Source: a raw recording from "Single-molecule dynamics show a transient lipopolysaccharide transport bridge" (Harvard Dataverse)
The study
The authors image single dye-labelled subunits (LptA, B, C, D or E) of the machine that carries LPS from the inner to the outer membrane, in live bacteria (inferred to be Escherichia coli), under several genetic and inhibitor conditions.

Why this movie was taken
It is one of many recordings in an arabinose dose series (0, 1, 5, 15, 30; concentrations unknown), collected to compare labelled LptC at different induction levels of LptC(G153R), a mutant with disrupted binding to LptA. This one is dose 15. Yellow to white: labelled LptC, the inner-membrane-anchored subunit (tag and dye unknown), by TIRF, which lights only the cell side next to the coverslip. Blue: cell bodies from one inverted phase-contrast still taken about 29 s earlier and repeated in every frame; it cannot show change and may be offset. 150 frames, 0.10 s apart, 0 to 15.2 s, the start of a 51 s recording; 30.7 µm square crop chosen for many spots, 0.080 µm per pixel. No stimulus is recorded during the movie. Smoothed, static background subtracted, fixed contrast with the brightest objects saturated, no bleach or drift correction. Spots may vanish by bleaching, blinking or leaving the lit zone; some may be dye on the glass.

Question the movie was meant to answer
How do labelled LptC spots behave over time in cells induced to make LptC(G153R), and do they move or stay in place?

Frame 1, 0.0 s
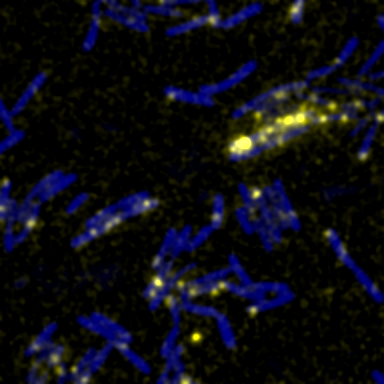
These rod-shaped bacteria, probably E. coli, build the LPS layer of their outer membrane with a machine that spans the envelope. From other work, the ATPase LptB drives LptF and LptG to extract LPS from the inner membrane. LptC, held there by one helix, passes it to LptA, whose jellyroll domains form a periplasmic bridge to LptD and LptE in the outer membrane. LptC in a complete bridge should be nearly immobile, because it is tied to slow-moving outer-membrane proteins, whereas unbridged LptC should diffuse within the inner membrane. LptC(G153R) binds LptA poorly, so inducing it could shift that balance; the background does not settle whether the labelled copies carry the mutation or compete with it.

At this moment most cells show only a few discrete LptC spots on the side facing the glass, some along the flanks and some near poles, consistent with sparse labelling. One group of elongated cells is far brighter, with saturated patches over a diffuse glow; these probably hold many dyes, from aggregation, damaged cells or heavy labelling, and cannot be read as single bridges. An isolated spot away from any cell is probably dye on the glass. Mobility cannot be judged from one frame.

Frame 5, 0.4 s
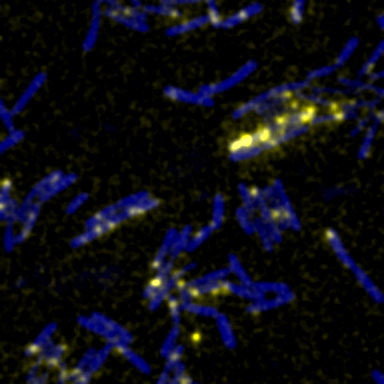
LptC seems to be in two states here: some copies move within the inner membrane while others stay put. In the very bright cells, the patches along the cell body rearrange from one 0.1 s frame to the next, and a spot on one flank is distinct in only a single frame. That is fast enough for a one-helix protein diffusing in the inner membrane, though with so many dyes, blinking and overlapping molecules could mimic movement. This reshuffling argues against a single rigid aggregate, although the saturated mass near one pole persists and only changes shape.

Elsewhere, a spot in the clustered cells and one at the pole of a lone rod stay within about a spot width, as expected for LptC held in a bridge, although 0.4 s is short and a pole can itself confine a mobile molecule. A signal appears in the same cluster by 0.1 s and lingers, while a polar spot on another cell fades. The off-cell spot stays fixed, so drift does not explain the motion.

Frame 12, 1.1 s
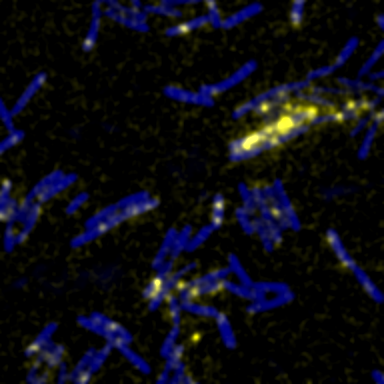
Mobile LptC keeps redistributing within the inner membrane of the bright cells: the saturated mass near the pole, which held through 0.4 s, does not stay there. By 1.1 s the pole itself is much dimmer, with the signal now farther along the cell, while patches nearer mid-cell converge into one. Over 0.7 s, shifts of up to about a micrometre would suit several unbridged one-helix proteins diffusing and overlapping, although individual molecules cannot be followed here.

LptC at the lone rod's pole stays within about 0.5 µm and loses brightness after 1.0 s without going dark. A faint signal about 2.6 µm down the cell is too far for membrane diffusion in 0.1 s, so it is probably another molecule. A spot in the compact cluster stays put until about 0.8 s, then fades; it could be bridge-bound LptC lost by bleaching, blinking or release, which the movie cannot distinguish. The persistent bright focus in the central cluster holds its position as tightly as the off-cell spot, to within about 0.1 µm. That is what LptC locked in a complete bridge should do, although dye on the glass would look the same.

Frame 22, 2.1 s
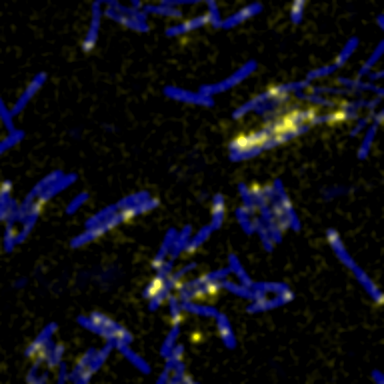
LptC in the bright cells shuttles back and forth within the inner membrane rather than flowing one way. Signal near one pole fades at 1.3 s as it concentrates toward the far end, then rebuilds at the pole by 1.4 s, splits into several foci and reshapes again. Diffusing, overlapping copies probably explain this, with blinking contributing, but individual molecules cannot be traced.

A second behaviour appears beside them: in a neighbouring thin cell, one LptC focus holds its position for the full second while signal around it changes. Another focus on a nearby flank, distinct from 1.8 s, stays put through 2.1 s. Both suit LptC tethered in a bridge, though small clusters or dye on the glass would look similar. In the compact cluster, a central spot fades after about 1.6 s while one at the edge brightens.

The lone rod's polar signal flickers without going dark, dipping to about half brightness near 1.9 s and recovering by 2.1 s within about 0.5 µm. That suits a blinking dye or more than one copy at the pole, which could confine mobile LptC by its shape alone.

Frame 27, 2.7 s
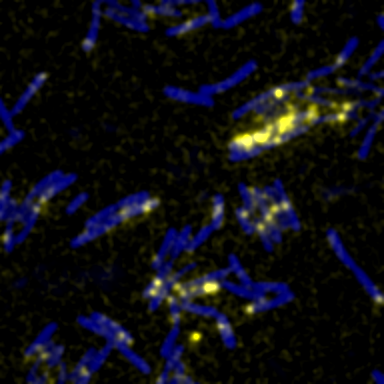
LptC stays put most convincingly in the central cluster, where the persistent focus has kept its place to within 0.2 µm since the movie began. In the compact cluster, two neighbouring spots brighten at 2.2 s where signal was already visible by about 2.0 s, and keep within about 0.4 µm through 2.7 s, while the one at the cluster's edge fades by about 2.4 s. In other work a one-helix test protein in this membrane diffused at 0.05 to 0.40 µm²/s [PMC4276291], which would carry it about 0.3 to 0.9 µm in half a second. Such short stillness therefore favours tethering only weakly, and a local membrane trap or small cluster could do the same.

The thin cell's focus weakens my earlier reading of steady tethering. It shifts roughly 0.4 µm by 2.4 s, then sharpens and holds. This could be a diffusing LptC being captured, or one molecule fading as another lights up nearby.

In the bright cells, LptC gathers near the pole by 2.3 s, breaks into several foci by 2.6 s and partly merges again, continuing the reshuffling. The lone rod's polar signal is gone by 2.4 s, and blinking, bleaching or departure all remain possible.

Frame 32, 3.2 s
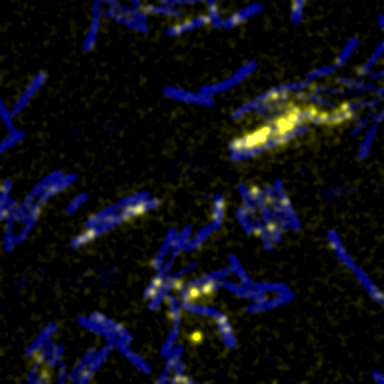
LptC's still phases look temporary here. The focus in the thin cell beside the bright ones stays compact through 2.9 s, then stretches along the cell at 3.0 s, becomes two-lobed and is only faint, scattered signal by 3.2 s. That order would suit copies leaving a tether or trap and diffusing in the inner membrane, but partial bleaching with mobile neighbours passing through would look the same.

The persistent focus in the central cluster is the exception: it dims by about a third from 2.7 s yet does not move, as if it held several dyes and one went dark on a fixed complex. On an adjacent cell of that cluster, a bright focus fades at 3.0 s while another about 1.2 µm along brightens to a peak at 3.1 s, through fast diffusion or a second copy lighting up.

In the compact cluster, the upper part of the central signal fades by 2.8 s. Of a lower pair, one spot stays within about 0.4 µm, which still fits tethered LptC, while the other creeps about 0.8 µm by 3.2 s, as an unbridged copy should. In the bright cells, signal merges near the pole by 2.9 s, then shifts inward, continuing the reshuffling.

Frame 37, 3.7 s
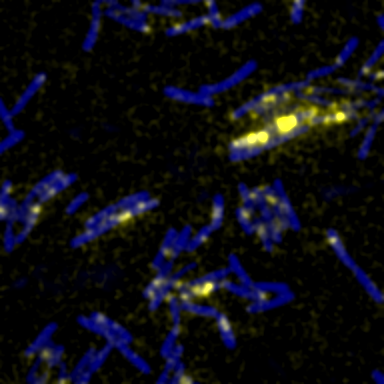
LptC in the brightest cells now splits between a confined and a mobile population. Two neighbouring lobes near mid-cell merge into one compact patch by about 3.4 s, which holds its place through 3.7 s, while the mass closer to the pole shrinks and resolves into two foci. Several copies may be trapped together at mid-cell while others diffuse past, but saturation hides how many molecules come and go.

In the compact cluster, the spot that had been creeping shifts a further 0.3 µm by 3.5 s and fades, while its stationary neighbour dims in place to weak signal by 3.7 s. Vanishing without first shifting fits tethered LptC whose dye went dark, though release and fast escape would look similar. The off-cell spot, still bright at 3.6 s, is gone at 3.7 s, showing that dye can probably go dark abruptly without any protein release.

The central cluster's persistent focus is dimmer than at the start but remains exactly in place, while a focus on the adjacent cell flares at 3.6 s. A polar spot returns on the lone rod, again favouring blinking or new arrivals.

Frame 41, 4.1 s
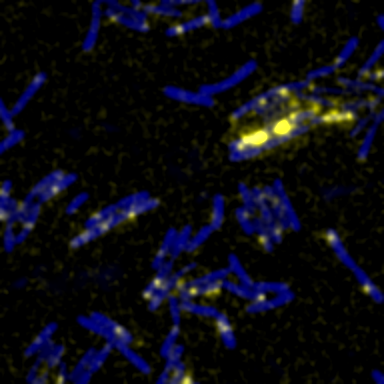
LptC's confined and mobile populations persist side by side in the brightest cells. The mid-cell patch remains compact, shifting poleward by only about 0.5 µm, while signal beside it reaches toward the pole at 3.8 s, fuses into one elongated mass at 3.9 s and draws inward by 4.1 s. Diffusing LptC near a trapped group is a likely cause, though saturation still hides individual copies.

On a flanking cell the contrast shows in single foci. A neighbouring pair draws apart from about 0.9 µm at 3.8 s to 1.8 µm at 4.1 s: one focus travels about 0.7 µm along the cell while the other shifts only about 0.3 µm. Such different behaviours side by side argue against whole-cell drift, and the traveller is probably an unbridged copy in the inner membrane.

Confinement ends elsewhere. A focus in the adjoining thin cell holds through 3.9 s, then gives way to a string of weaker foci along the cell by 4.1 s, as expected if several copies were released, or if dyes bleached while others lit up. In the compact cluster, a spot on one flank stays within a spot width from 3.8 to 4.0 s, then vanishes; a lower-edge spot holds from 3.9 s. These brief stationary phases fit tethering but do not prove complete bridges.

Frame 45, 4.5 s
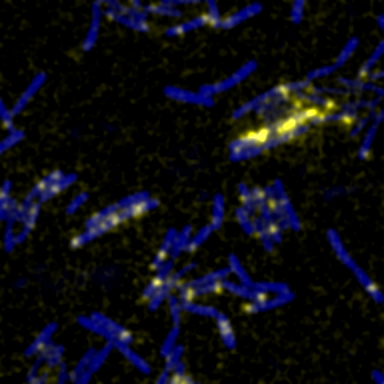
LptC's mobile pool in the brightest cells spreads away from mid-cell while some copies stay confined. The mid-cell patch shrinks by 4.3 s, a separate focus forms farther along the cell at 4.4 s, and signal bridges the two at 4.5 s. The approximately 1.8 µm spread in 0.4 s is probably diffusing LptC rather than a moving aggregate, although bleaching and new arrivals could contribute. The trapped group I inferred at mid-cell therefore seems leaky.

In the adjoining thin cell, the string of foci thins to one bright focus near its end by 4.3 s. That focus holds its place through 4.5 s while dimming, which suits capture followed by dye loss, or merely loss of its neighbours.

Elsewhere LptC stays put. On the lone rod, the polar signal is gone by 4.2 s while a spot near the opposite end persists within about 0.4 µm throughout. In the compact cluster, the lower spot likewise persists and a central one joins it from 4.3 s. Both fit tethering, but local trapping remains possible.

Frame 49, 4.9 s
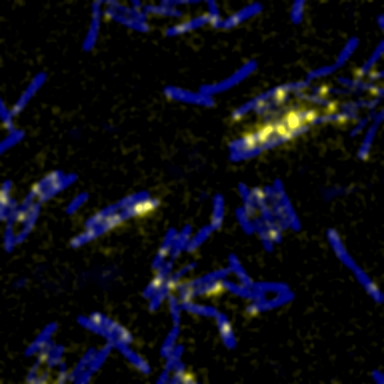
LptC now shows both behaviours in spots discrete enough to follow. Beside the brightest cells, a focus appearing at 4.6 s advances about 0.2–0.3 µm per frame, covering roughly 0.6 µm by 4.9 s. This probably reflects an unbridged copy diffusing in the inner membrane, although successive blinking molecules could mimic it. A neighbouring flank focus stays within about 0.3 µm, which suits tethering and argues against drift.

In the brightest cells, the mid-cell patch shifts about 0.5 µm by 4.7 s, then rounds up and holds; the focus farther along, formed at 4.4 s, stays nearly fixed but dims. Mobile copies may be joining a locally trapped group. The thin cell's end focus stretches at 4.8 s and weakens, suggesting release or bleaching.

In the compact cluster, the central spot shifts and vanishes by 4.7 s, weakening my tethering reading for it; the lower spot persists. In the paired rods, LptC concentrates near one end by 4.9 s, through diffusion, blinking or both.

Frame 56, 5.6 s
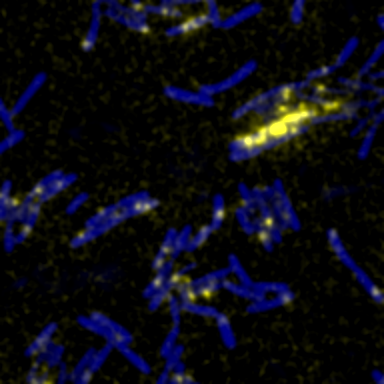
LptC held in place for several frames is released or lost at different sites. In the brightest cells, the rounded mid-cell patch keeps its position through 5.1 s, then breaks up by 5.3 s as signal gathers about 1.5 µm nearer the pole, and by 5.6 s much of it fuses into one elongated mass. The trapped group thus seems temporary, though overlapping dyes still hide individual copies. Beside it, a discrete focus stays within about 0.2 µm until 5.5 s, then stretches at 5.6 s, as if LptC left a tether or trap or a mobile neighbour arrived.

The lower spot in the compact cluster corrects my tethering reading: it creeps about 1 µm in small steps by 5.6 s, probably slow or hindered diffusion.

In the central cluster, the signal compacts at 5.1 s, then becomes two foci about 1.4 µm apart that largely hold. The paired rods' end focus persists to 5.3 s and dims sharply by 5.4 s, through bleaching, blinking or dispersal.

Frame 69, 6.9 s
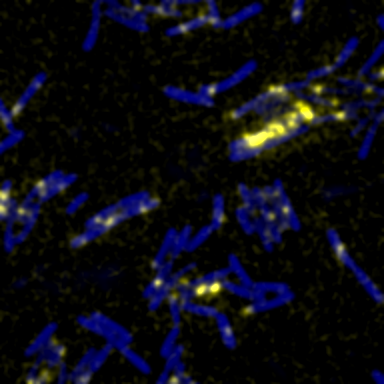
LptC moves out of mid-cell in the brightest cells and collects in two zones. The fused mass from 5.6 s breaks into a chain of foci by 6.0–6.3 s, and by 6.9 s signal is strongest toward the near pole, with a compact focus toward the far end. That far focus stays within about 0.4 µm from 6.0 s while the rest reshuffles, consistent with mobile LptC exchanging around a trapped group. Saturation and blinking still prevent tracing of copies.

Around them, confined LptC is clearer. One flank focus keeps within about 0.5 µm throughout, despite dimming at 6.3 s; another is missing then but returns to nearly the same place. Reappearance in place suits a blinking dye on tethered LptC.

In the compact cluster, a spot flickers in place until 6.7 s, then two others appear nearby. The central cluster's two foci did not hold as I implied: they blend by 6.0 s and separate again by 6.9 s. The lone rod's far-end spot is lost after 6.0 s, through bleaching or release.

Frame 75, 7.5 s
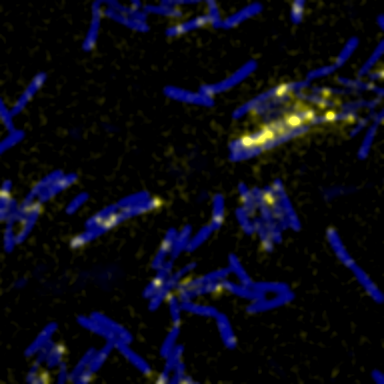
LptC alternates between local confinement and movement in the brightest cells. The far-end focus I read as a trapped group breaks up at 7.0 s, so that trapping was brief. Two compact foci nearby then stay within about 0.4 µm through 7.5 s. Closer to the other pole, signal separates into foci by 7.1 s, fuses into one elongated mass at 7.3 s and spreads poleward by 7.5 s, which suits diffusing copies passing fixed groups, though blinking could contribute.

A flank focus tightens and remains within about 0.5 µm, whereas the thin cell's end focus gives way to two, one shifting about 0.5 µm inward as it brightens.

In the compact cluster, one spot appears at 7.1 s and largely holds, while an edge spot vanishes by 7.3 s. The central cluster's paired foci blend and weaken to scattered signal, yet a neighbouring focus stays fixed throughout. That contrast favours tethered LptC beside mobile copies, although fixed dye on the glass remains possible.

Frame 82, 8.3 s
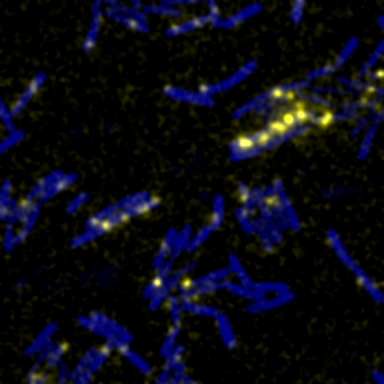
LptC near mid-cell in the brightest cells stays confined while its neighbours keep moving. One focus keeps within about 0.5 µm for the whole 0.8 s, yet signal nearer the pole dims at the pole by 7.8 s, refills it by 8.0 s, splits into two foci at 8.1 s and leaves mainly the polar one by 8.3 s. That contrast suits mobile copies diffusing past a tethered or trapped group. A focus toward the far end dims sharply at 7.8 s and returns in place by 8.1 s, which favours blinking or copies exchanging at a trap.

On the lone rod, a spot lights up by 7.8 s about 0.6 µm inward of where the far-end spot was lost after 6.0 s, then creeps roughly 0.5 µm farther inward by 8.3 s. This is probably an unbridged copy diffusing slowly, whether the same molecule relit or a new one, rather than LptC tethered at a fixed site.

In the central cluster, the steady focus persists while scattered signal nearby condenses into a second focus by 8.3 s, possibly by capture. The paired rods' lower end goes dark by 8.1 s, through release or dye loss.

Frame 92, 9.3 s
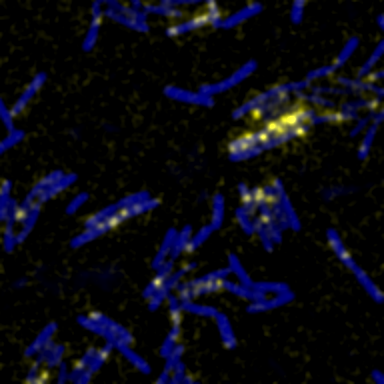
LptC in the brightest cells thins out at the pole while collecting nearer the far end. The polar focus holds until 8.6 s, splits in two by 8.8 s and is diffuse by 9.0 s, while neighbouring foci fuse into one compact patch by 9.1 s that remains at 9.3 s. Mobile copies accumulating around a temporary trap could do this, though bleaching and new arrivals could contribute.

The capture I suggested in the central cluster looks short-lived: the second focus breaks up, reforms with a neighbour by 9.1 s, then spreads into a chain along the cell by 9.3 s. The adjacent steady focus flickers but stays within 0.2 µm of its starting place, which suits tethered LptC, though dye on the glass would look the same.

The lone rod shows a mobile copy clearly, because it carries so few spots. Its far-end spot creeps about 0.7 µm farther inward by 9.1 s and then dims, so this is diffusion, not a fixed bridge. A second spot appears nearer the opposite pole at about 9.0 s, too far away to be the same molecule. At another rod's tip, a spot wanders over about 0.6 µm from 8.6 s, as a mobile protein held only by the shape of the pole could.

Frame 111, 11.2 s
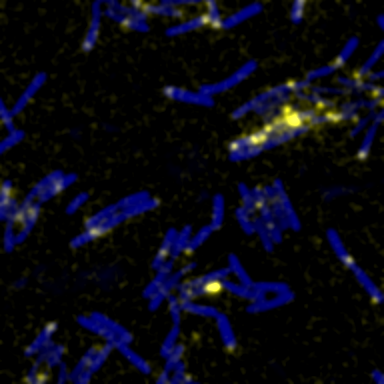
LptC held in one place is now lost in a single step. The central cluster's steady focus, which had kept within 0.2 µm since 0.0 s, is present at 10.1 s and gone at 10.2 s without shifting first. Ten seconds of stillness is what a complete bridge to the slow outer membrane should give, and a one-frame loss with no moving spot nearby favours dye going dark over release, though dye stuck to the glass cannot be excluded.

On an adjacent cell of that cluster, signal rises over about 0.3 s into a focus that is saturated by 10.7 s and remains so at 11.2 s, shifting by no more than about 0.5 µm. Capture of several mobile copies fits, but clustering or newly fluorescent copies could do it too.

In the brightest cells, the patch that formed by 9.1 s loosens into diffuse signal at 10.6 s, then reforms within about 0.3 µm of its former site. Closer to the pole, one small focus stays within about 0.1 µm while signal around it comes and goes, so a few copies there may be bridged.

On the lone rod, LptC nearer one pole drifts about 0.8 µm poleward by 10.4 s, then more than 1 µm back by 11.2 s, as diffusion should. A spot lights up at the opposite tip by 10.6 s. The off-cell spot that went dark at 3.7 s has returned faintly in exactly the same place, showing that dyes here can recover.

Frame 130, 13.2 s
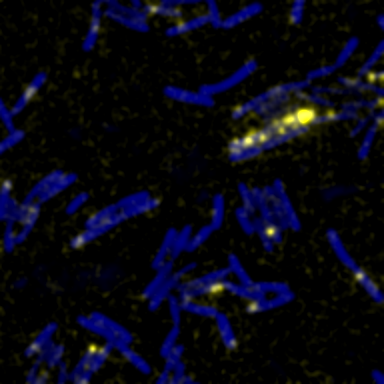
LptC goes from moving to held within one trace. In the compact cluster, a spot appearing near the centre at 11.7 s travels about 1.1 µm in 0.7 s, then stays within about 0.3 µm at the cluster's lower part from 12.4 s and brightens to saturation at 13.2 s. This suits an unbridged copy diffusing until it is captured, by a bridge or another trap, with a second copy perhaps joining it. A flank spot in the same cluster holds from 11.5 to 12.5 s, then disappears.

LptC in the brightest cells keeps regrouping near mid-cell. The saturated patch there shrinks by 11.5 s, as signal nearer the pole brightens by 11.8 s. It refills by 12.2 s, spreads into a chain by 12.5 s and is compact again by 13.2 s, about 1 µm farther from that pole. This favours a loose, shifting gathering of mobile copies over one fixed trap, weakening my last reading, though blinking could contribute. By contrast, a discrete focus beyond it appears by 12.5 s and stays within about 0.2 µm while dimming, consistent with tethering.

The central cluster's pile-up is brief: it dims sharply by 11.5 s, yet weaker signal remains within about 0.6 µm, suggesting several copies left or bleached. The lone rod loses its tip spot, while another, about 2.7 µm inward, holds within about 0.5 µm from 11.8 s, suiting capture or a newly lit copy.

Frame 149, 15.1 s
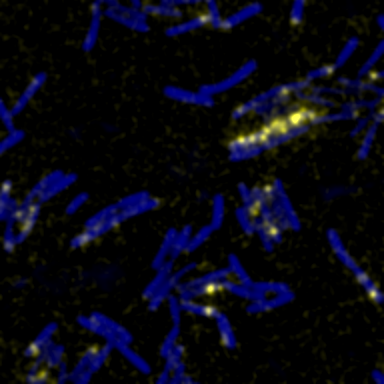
LptC ends this clip still split between mobile and confined behaviour, with fewer copies visible. In the brightest cells, the saturated mid-cell patch shrinks by 13.5 s, its signal spreads along the cell as a chain by 14.5 s, and a compact focus reforms by 15.1 s about 0.8 µm nearer the pole. Diffusing copies that gather loosely explain this best. The focus beyond it, which I read as tethered, is lost by 13.8 s. Signal has fallen by more than a third since the first seconds, by the same fraction in these cells and in the rest of the field, so bleaching is the likely cause.

In the compact cluster, the captured LptC broadens at times but stays centred within about 0.4 µm, while several neighbours light up from 13.8 s. Bleaching cannot add signal, so copies probably diffuse into the lit zone or dyes recover from blinking. In the central cluster, the focus shifts about 1 µm along the cell by 13.8 s, weakens, and is compact again by 15.1 s about 0.6 µm from where it began, as a mobile group would behave. The lone rod's tip spot returns by 13.9 s, holds for about half a second, then moves about 0.7 µm inward by 14.8 s.

Confinement lasting seconds suits bridge-bound LptC, but this clip alone cannot show the mutant's effect.

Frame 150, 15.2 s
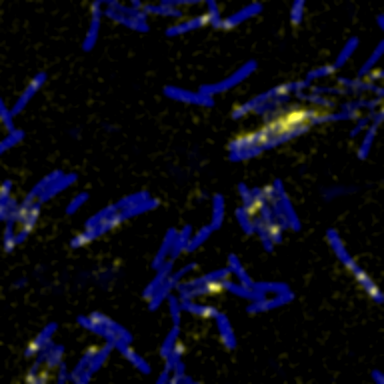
LptC keeps both behaviours in this last 0.1 s step, a change no larger than the usual frame-to-frame flicker. In the brightest cells, the mid-cell gathering spreads along the cell and joins its neighbours into one elongated mass, its peak shifting only about 0.3 µm, while the separate foci nearer the pole blur and dim. A one-helix protein would probably move only a few tenths of a micrometre in that time, so short steps by several overlapping copies, plus blinking, are more likely than one group travelling.

LptC elsewhere mostly stays put. The compact cluster's lower spot and both spots on the lone rod remain within about 0.25 µm, so appreciable drift is ruled out; for the lone rod's spots, which have both wandered before, one short step says little about tethering. A flank signal in the compact cluster now resolves into two adjoining foci, so it probably held at least two copies. The central cluster's focus shifts by about 0.3 µm, as a mobile group would.

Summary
LptC is anchored in the inner membrane by one helix. From other work, it passes LPS to LptA, whose bridge leads to the outer membrane. Inner-membrane proteins tied to outer-membrane ones take on their low mobility, as shown for TolA [PMC5852019], so bridged LptC should be nearly immobile and unbridged LptC should diffuse. Both behaviours appear throughout these 15.2 s, but moving is far commoner.

Isolated spots outside the brightest cells typically shift about 0.35 µm in 0.5 s, an apparent diffusion of about 0.05 µm²/s. That is at the slow end of the 0.05 to 0.40 µm²/s reported for a one-helix test protein [PMC4276291], and linking nearby spots and long exposures probably bias it low. Only about 6% stay within 0.15 µm over the same time. In the brightest cells, LptC repeatedly gathers, spreads and regroups, sometimes over more than 1 µm in under half a second, as overlapping mobile copies would.

The clearest immobile LptC is in the central cluster: one focus holds its place from 0.0 to 10.1 s as tightly as off-cell dye, dims in place from 2.7 s, and vanishes in one frame by 10.2 s. Total signal falls by about 37% by the last 3 s, equally in bright cells and elsewhere, probably through bleaching.

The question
Labelled LptC does both: most spots move and a few stay in place. Movement is best seen on the flanking cell at 3.8–4.1 s, beside the brightest cells at 4.6–4.9 s, and on the lone rod, where a spot creeps about 1 µm inward between 7.8 and 9.1 s. Immobility is best seen at the central focus. Many spots that stay within a spot width for half a second are only slow, so brief stillness is weak evidence for a bridge. The fixed foci and the off-cell spot argue against drift.

Immobility suits bridge-bound LptC but does not prove it, because dye on the glass moves just as little. Disappearance cannot be read as release. Among cell-associated tracks of at least 1.5 s, nearly immobile ones make up 15 of 205 in two uninduced recordings, 6 of 301 in two at dose 15 including this one, and 12 of 186 in one at dose 30. These few recordings show no steady dose trend, so the effect of LptC(G153R) stays open, as do bridge lifetimes.

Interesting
In the compact cluster, one LptC travels about 1.1 µm between 11.7 and 12.4 s, then stays within about 0.4 µm to the end. This could be an unbridged copy joining a bridge, although its residual wandering exceeds that of the central focus, so a looser trap is possible. Confidence is moderate that it moved and stopped, low that a bridge formed. Two-colour imaging with LptD would test it.

LptC signal is much stronger in one group of cells, which stays brightest throughout. The difference is clear but its cause is not: uneven expression, labelling or damage. Within that group one small focus stays within about 0.1 µm from about 8 to 11 s while its neighbours reshuffle. Measuring labelled LptC, LptC(G153R) and viability cell by cell would help.

The off-cell spot goes dark in one frame at 3.7 s and returns faintly at the same place from about 8 s. Dyes here can therefore recover, or the spot held several, so foci that reappear in place need not mark reusable Lpt sites. Confidence is high for the event. Fixed-cell blinking controls would measure how often it happens.

Most mobile spots are slow. LptC held in LptBFG without a complete bridge might move this way. Confidence is low; tracking LptC alongside LptB, with and without LptA depletion, would test it.

